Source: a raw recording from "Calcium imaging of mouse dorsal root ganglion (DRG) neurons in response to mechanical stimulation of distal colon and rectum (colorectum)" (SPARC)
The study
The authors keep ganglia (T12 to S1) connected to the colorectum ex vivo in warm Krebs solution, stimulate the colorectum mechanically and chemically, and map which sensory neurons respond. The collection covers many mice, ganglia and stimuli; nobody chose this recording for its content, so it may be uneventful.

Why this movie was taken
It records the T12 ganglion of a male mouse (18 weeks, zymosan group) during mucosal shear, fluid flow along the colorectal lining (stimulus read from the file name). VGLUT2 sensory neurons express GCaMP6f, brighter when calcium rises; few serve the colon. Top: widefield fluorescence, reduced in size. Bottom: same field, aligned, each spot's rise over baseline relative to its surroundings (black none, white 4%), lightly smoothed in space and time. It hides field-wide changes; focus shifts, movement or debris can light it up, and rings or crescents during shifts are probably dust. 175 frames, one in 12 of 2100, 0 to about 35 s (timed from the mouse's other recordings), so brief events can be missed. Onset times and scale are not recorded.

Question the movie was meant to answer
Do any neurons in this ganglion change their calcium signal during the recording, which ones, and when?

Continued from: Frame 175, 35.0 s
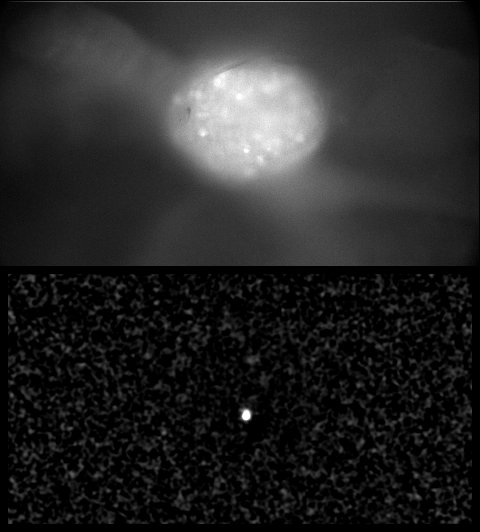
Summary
Sensory neurons in the T12 ganglion carry signals from peripheral tissue to the spinal cord. When spikes reach a soma, calcium enters and GCaMP6f brightens, then dims as calcium is cleared.

Most neurons stayed quiet. Two neighbours near one margin were raised at 0.0 s and gave intermittent, often opposite rises. The inner one peaked again near 3.8 s. The edge-side one peaked near 1.0 s, rose again from 4.8 s to nearly 4% above its surroundings at 6.2 s, fell from 7.2 s and reached rest by about 9.9 s; it probably had two small events, at 13.5–14.5 s and 24.1–24.7 s. The preparation swung from about 5.8 to 12 s, lighting crescents across ganglion and trunk together. A mid-ganglion neuron probably rose in two steps from 25.7 s and stayed near 1.2–1.4% to the end. A small spot appeared by 31.8 s, after a dark body had drifted across, and reached about 10%; it could be a firing neuron or debris.

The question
The movie answers this partly. The best candidate is the pair's edge-side neuron, with its main event from 4.8 s. It rose about a second before any measurable displacement and fell while similar swings continued, and a visible soma between the pair barely changed, so movement or focus is an unlikely cause. Its partner is nearly as convincing, at 0.0 s and from 3.0 to about 5 s; in this ganglion's three other recordings opened for comparison, two of them of distension, a signal at this place rises for a few seconds too. The mid-ganglion neuron is weaker. The spot at 35.0 s is a definite local brightening of uncertain origin.

Stimulus timing is not recorded, but the tissue may report it. In the distension recordings the ganglion shifts in four plateaus, and both shear recordings hold one bout of swings lasting about seven seconds. Flow therefore probably ran from about 5.8 to 13 s here. No neuron clearly began a rise in that window, so these events look more spontaneous than shear-driven, though flow could have started before the tissue visibly moved. In other work, sensory neurons in inflamed animals show spontaneous calcium transients (PMC11017743).

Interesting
1. The neighbouring neurons twice changed in opposite directions, near 1.0 s and 4.8–5.6 s, which suggests independent firing. In other work, colonic inflammation increases gap-junction coupling among satellite glia and, less often, between DRG neurons (PMC4602093); simple coupling should instead make them rise together. Confidence is moderate that they are separate, low about why. All 2100 frames, a calcium-insensitive reference signal and a gap-junction blocker would test this.

2. The small spot sagged by about a third near 34.4 s and recovered, without returning to rest. It could be uneven firing, calcium overload in a damaged neuron, or a particle. The dark body left before it appeared, and a signal at nearly the same place in the other shear recording faded over roughly ten seconds, which mildly favours a cell. Longer recording, refocusing, washing and tetrodotoxin could separate these.

3. The ganglion swung roughly once a second, then settled by about 13 s. Pulsed flow tugging the nerve is the likeliest cause, because migrating contractions of the mouse colon last about a minute (PMC3625748). The edge-side neuron's rise preceded the swings, so they probably did not start it. Synchronised flow and pressure records, with colorectal video and a smooth-muscle relaxant, would test the source.

